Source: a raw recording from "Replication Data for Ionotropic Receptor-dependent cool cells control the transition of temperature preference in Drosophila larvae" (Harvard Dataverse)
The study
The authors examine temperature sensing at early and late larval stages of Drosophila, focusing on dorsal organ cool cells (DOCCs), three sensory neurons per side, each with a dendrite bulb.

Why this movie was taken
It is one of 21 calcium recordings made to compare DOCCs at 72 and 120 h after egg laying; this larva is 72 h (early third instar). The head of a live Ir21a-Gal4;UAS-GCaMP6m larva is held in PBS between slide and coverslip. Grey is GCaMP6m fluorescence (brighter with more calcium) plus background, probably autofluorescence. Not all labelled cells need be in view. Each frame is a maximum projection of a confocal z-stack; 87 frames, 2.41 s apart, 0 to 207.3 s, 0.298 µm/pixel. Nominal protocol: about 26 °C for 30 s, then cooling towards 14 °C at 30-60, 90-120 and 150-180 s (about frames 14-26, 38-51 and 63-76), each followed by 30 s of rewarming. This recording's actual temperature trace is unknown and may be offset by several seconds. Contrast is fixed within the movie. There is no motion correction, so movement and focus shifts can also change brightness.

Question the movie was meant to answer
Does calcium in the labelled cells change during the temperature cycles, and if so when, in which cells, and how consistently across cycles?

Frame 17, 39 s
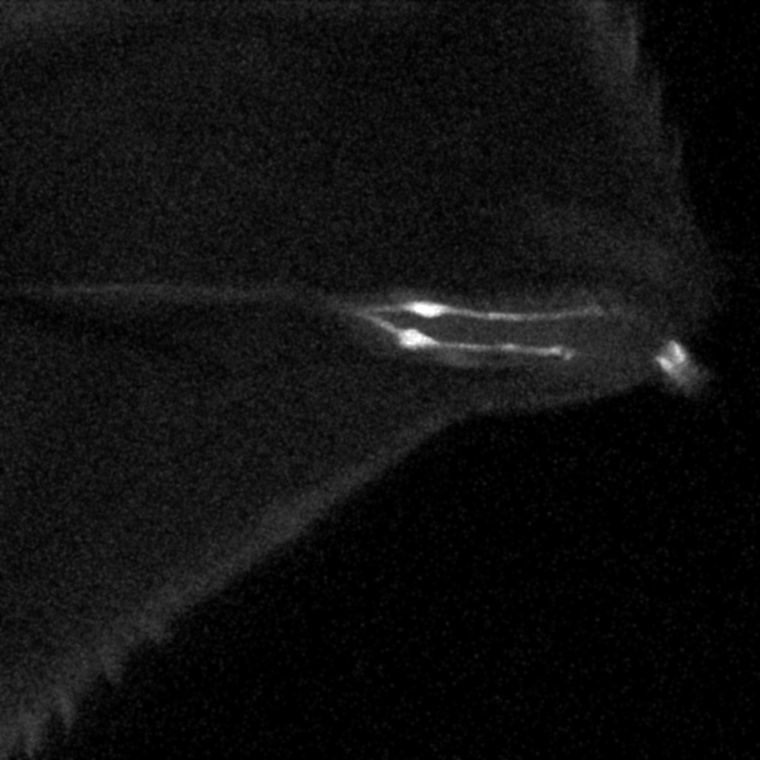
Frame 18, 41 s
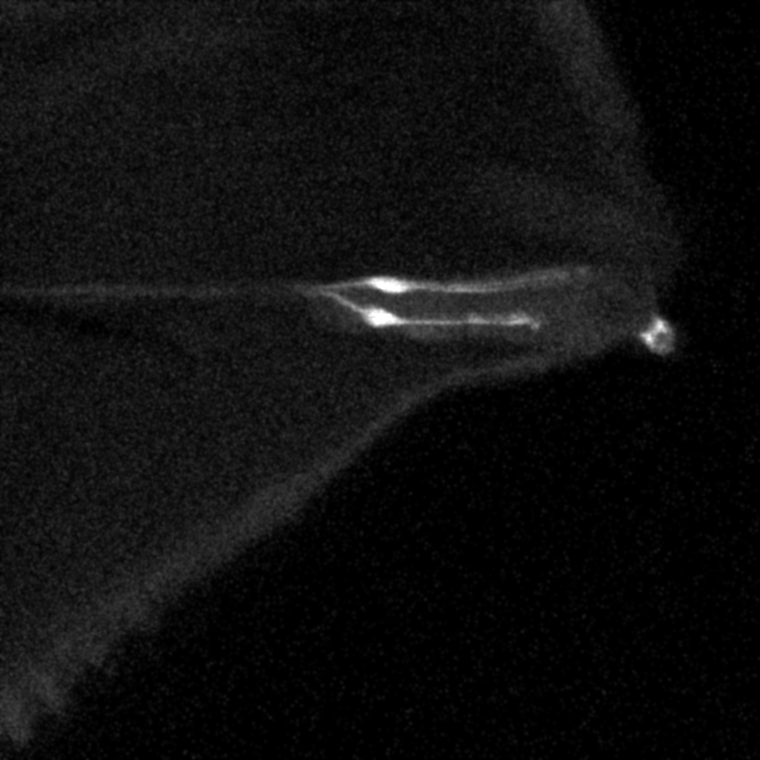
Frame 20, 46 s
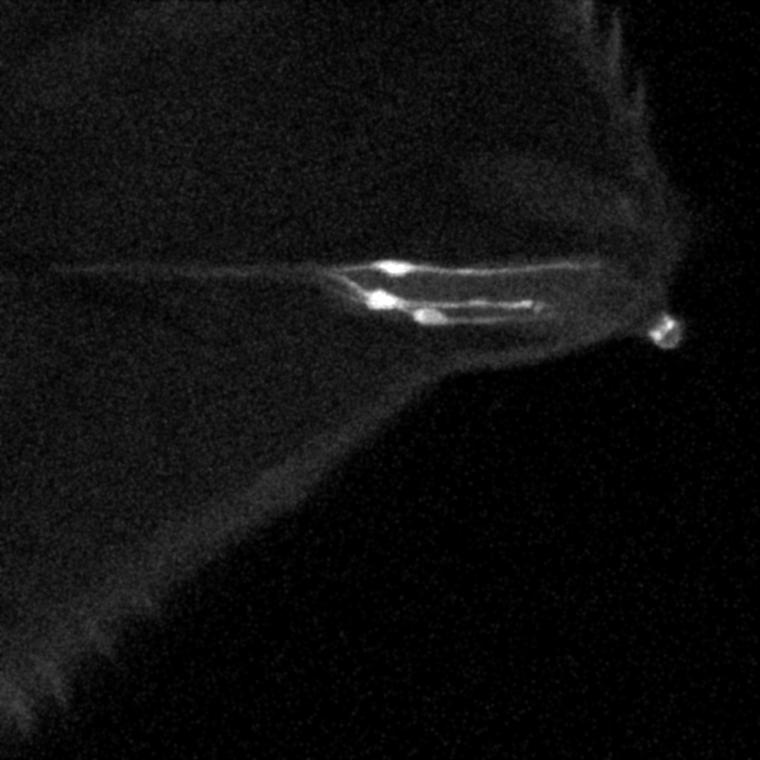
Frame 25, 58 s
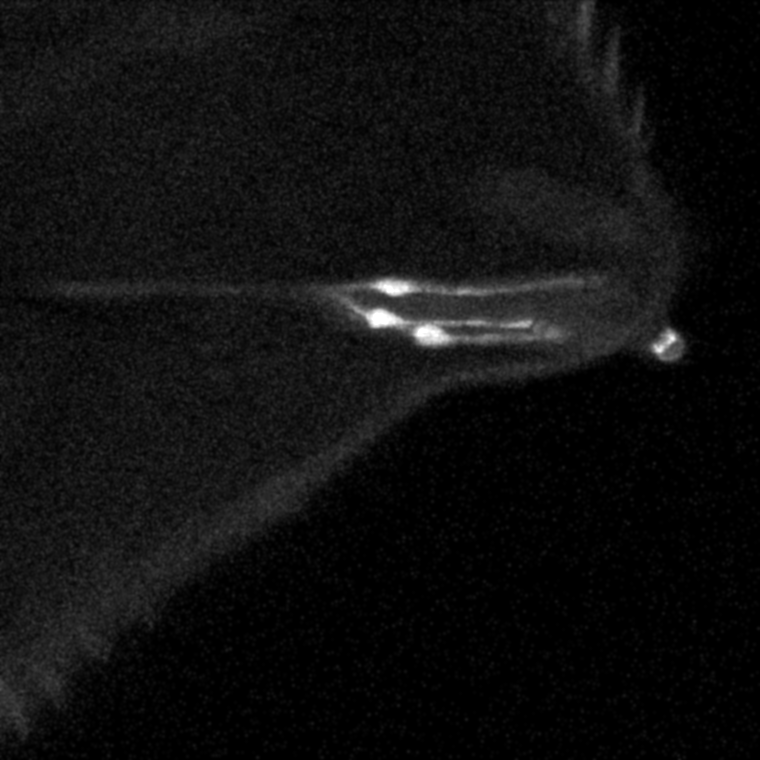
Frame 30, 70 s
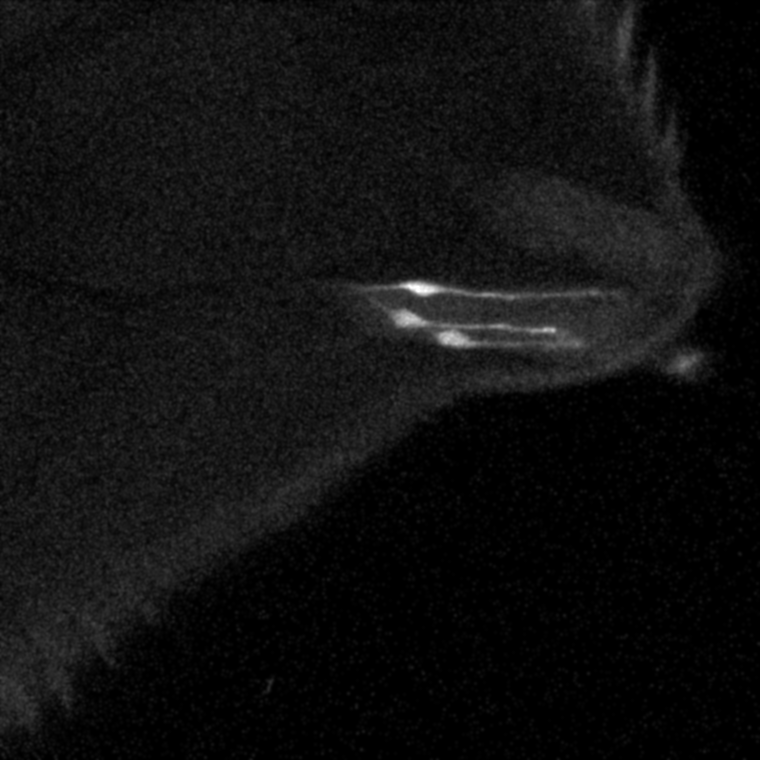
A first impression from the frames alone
Early pair starts later in each cycle while the third cell's timing barely moves, so the responses converge. Seen: the early pair is bright by 34-36 s in cycle 1, the upper soma only at 99 s in cycle 2 and only at 162-164 s in cycle 3 (notes: half-rise about 3-4, 9 and 13-14 s after the nominal switch). The third cell starts about 15, 15 and 18 s after it, so the lag shrinks from about 12 to 5-6 s. The tip structure's focus shift recurs at 29, 89 and 149 s and acts as an internal cycle marker, so the slip is unlikely to be a clock error. A pure delay of the stimulus would move all three cells equally. Inference: either the early pair adapts or stays suppressed by warming, or each rewarming overshoots the starting temperature. In the second case a warm threshold is crossed much later and a colder threshold hardly later, which would give the convergence with no adaptation. The two readings have very different meanings for early and late comparisons.

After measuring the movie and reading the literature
Cool-sensing pair responds later with each cooling
In a fly larva cooled three times, two cool-sensing neurons switch on about ten seconds later by the third cooling while a third shifts only about three seconds; the delay of the early neurons appears in all five larvae where it could be measured, but the catching-up in only two of four, and whether warmer starts or adaptation cause it is untested.

The deciding test, alignment to measured temperature, could not be run, and one model comparison went against my preferred cause. What follows separates what is seen from what is inferred.

Each larval dorsal organ has three cool cells: two that usually respond early and together (A-type) and an anterior, slower one (B-type). Here identity is inferred from position and timing.

Seen in the main larva: after registration, the two early cells half-rise 2.9 and 3.3 s after the nominal first cooling, 8.4 and 10.3 s after the second, 12.7 and 14.5 s after the third. The anterior cell does so at 14.8, 15.1 and 18.2 s. Its lag behind the upper cell shrinks from 11.9 to 5.5 s. The upper dendrite agrees; the lower dendrite, at half-height, slips only 5-6 s because its first rise has two steps. The tip structure marks 29, 89 and 149 s, so the clock did not slip. All three cells also fall earlier each cycle, and the early pair is dimmer before each later cooling.

Elsewhere: early cells slip in 5 of 5 measurable larvae, by about 8-14 s. Convergence is clear in 2 of 4 larvae where the third cell could be followed. It is strong in GCaMP_6_4_1235 (lag about 10, 3, 2 s), ambiguous in GCaMP_6_20_1426, and absent in GCaMP_6_24_1453, where both cells slip about 8 s. It is therefore not a rule for the cell types.

Inferred: later cycles probably start warmer. The Peltier was driven at 2 A with no feedback described, and a later paper with the same device gives a room-temperature start and 26-28 C rewarming. A thermal model with overshoot, drift and fixed thresholds fits to RMS 1.33 s, against 2.84 s with neither. But an early-cell threshold shift with equally many parameters fits to 1.01 s, and the overshoot fit fails most on the third cell in cycle 1. The shift it needs is very large. I put stimulus history at about 65% and adaptation at about 25%.

Maximum projection and focus are unlikely to make the early-cell slip, which recurs in differently placed larvae. They could have delayed the apparent first onset of the third cell, on which convergence depends; without z-stacks this is untested.

The source pools cells and reports peak ratios. The nearest paper opened, PMC11459462, gives the A/B order; the cycle-to-cycle change is what I did not find in print, with two relevant papers unreadable. Its main value is as a caution for pooled traces.

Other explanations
1. Early cells adapt or shift their threshold colder after cycle 1 (about 25%). For: best fit (RMS 1.01 s), earlier falls, dimmer baseline. Against: the fitted shift is very large (0.40 and 0.53 of the cooling drive), its switch time (30.9 s) also misses the tip marker, and in GCaMP_6_24_1453 the late cell slips as much as the early one. The source reports only subtle decline during a 60 s cool hold, which tests amplitude, not threshold. Not excluded; a mixture with thermal drift is possible.
2. Threshold shift common to all cells, no overshoot: RMS 1.69 s.
3. Clock slip: rejected in the main movie by the 60 s tip marker. Not checked in the others, whose nominal times were used.
4. Focus, movement, projection (about 5-10% as a major part). Maximum projection could hide a cell that leaves the z-stack; the raw stacks are not available. For the early pair this is unlikely (5 of 5 larvae, soma and upper dendrite agree). For the third cell in cycle 1 it is untested: it is faint at frames 15-19 and jumps from 59 to 174 grey units in about one step, though its dendrite rises at the same time.
5. Saturation: somata clip in all cycles, most in cycle 1; onsets at 15-25% still slip.
6. Bleaching: may lower baselines, does not delay onsets by 10 s.

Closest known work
Nearest opened: PMC11459462, same lab: two A-type and one most-anterior B-type DOCC; A-type usually faster and nearly synchronous. Same: early pair, late anterior cell. Left as new: the change of onset across repeated cycles and its variable convergence, not found in the passages read.
PMC9701816 (opened): same cooler; 50% rise and fall times, first cycle only; room-temperature start, 26-28 C rewarming. No cycle or cell-type comparison in passages read.
PMC10641456 (opened in part): small sine waves, cells averaged because identity was uncertain.
PMC4851551 (opened in part): averaged DOCC responses to sinusoidal temperature.
PMC12377508 (not opened; search opening only): temperature experience changes thermosensory neurons.
Klein 2015 (PMC4299240) and Hernandez-Nunez 2021 (PMC8397275) were tried and are not in the open collection; they may already contain this.

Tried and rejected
Constellation tracking failed in most of GCaMP_6_24_1453 after cycle 1, in GCaMP_6_4_1235 frames 1-16 and in parts of GCaMP_6_18_1553; replaced by per-frame blob peaks or, for GCaMP_6_18_1553, coarse reading of peak values in a check. In GCaMP_6_20_1426 the tracked third-cell trace gives half-rises of 5.7, 9.4, 19.7 s, i.e. no convergence at half-height against the pair (0.6-0.7, 8, 13-15), but it is contaminated by its neighbour; by the time the soma is separable (about 17-19, 20-22, 21 s) it would converge. Counted as ambiguous. First thermal fits (RMS 1.84-2.0 with overshoot, 3.01 without) were superseded by a check. Head displacement is cyclic but drifts and lags, so it is not used as a thermometer. A check errored.

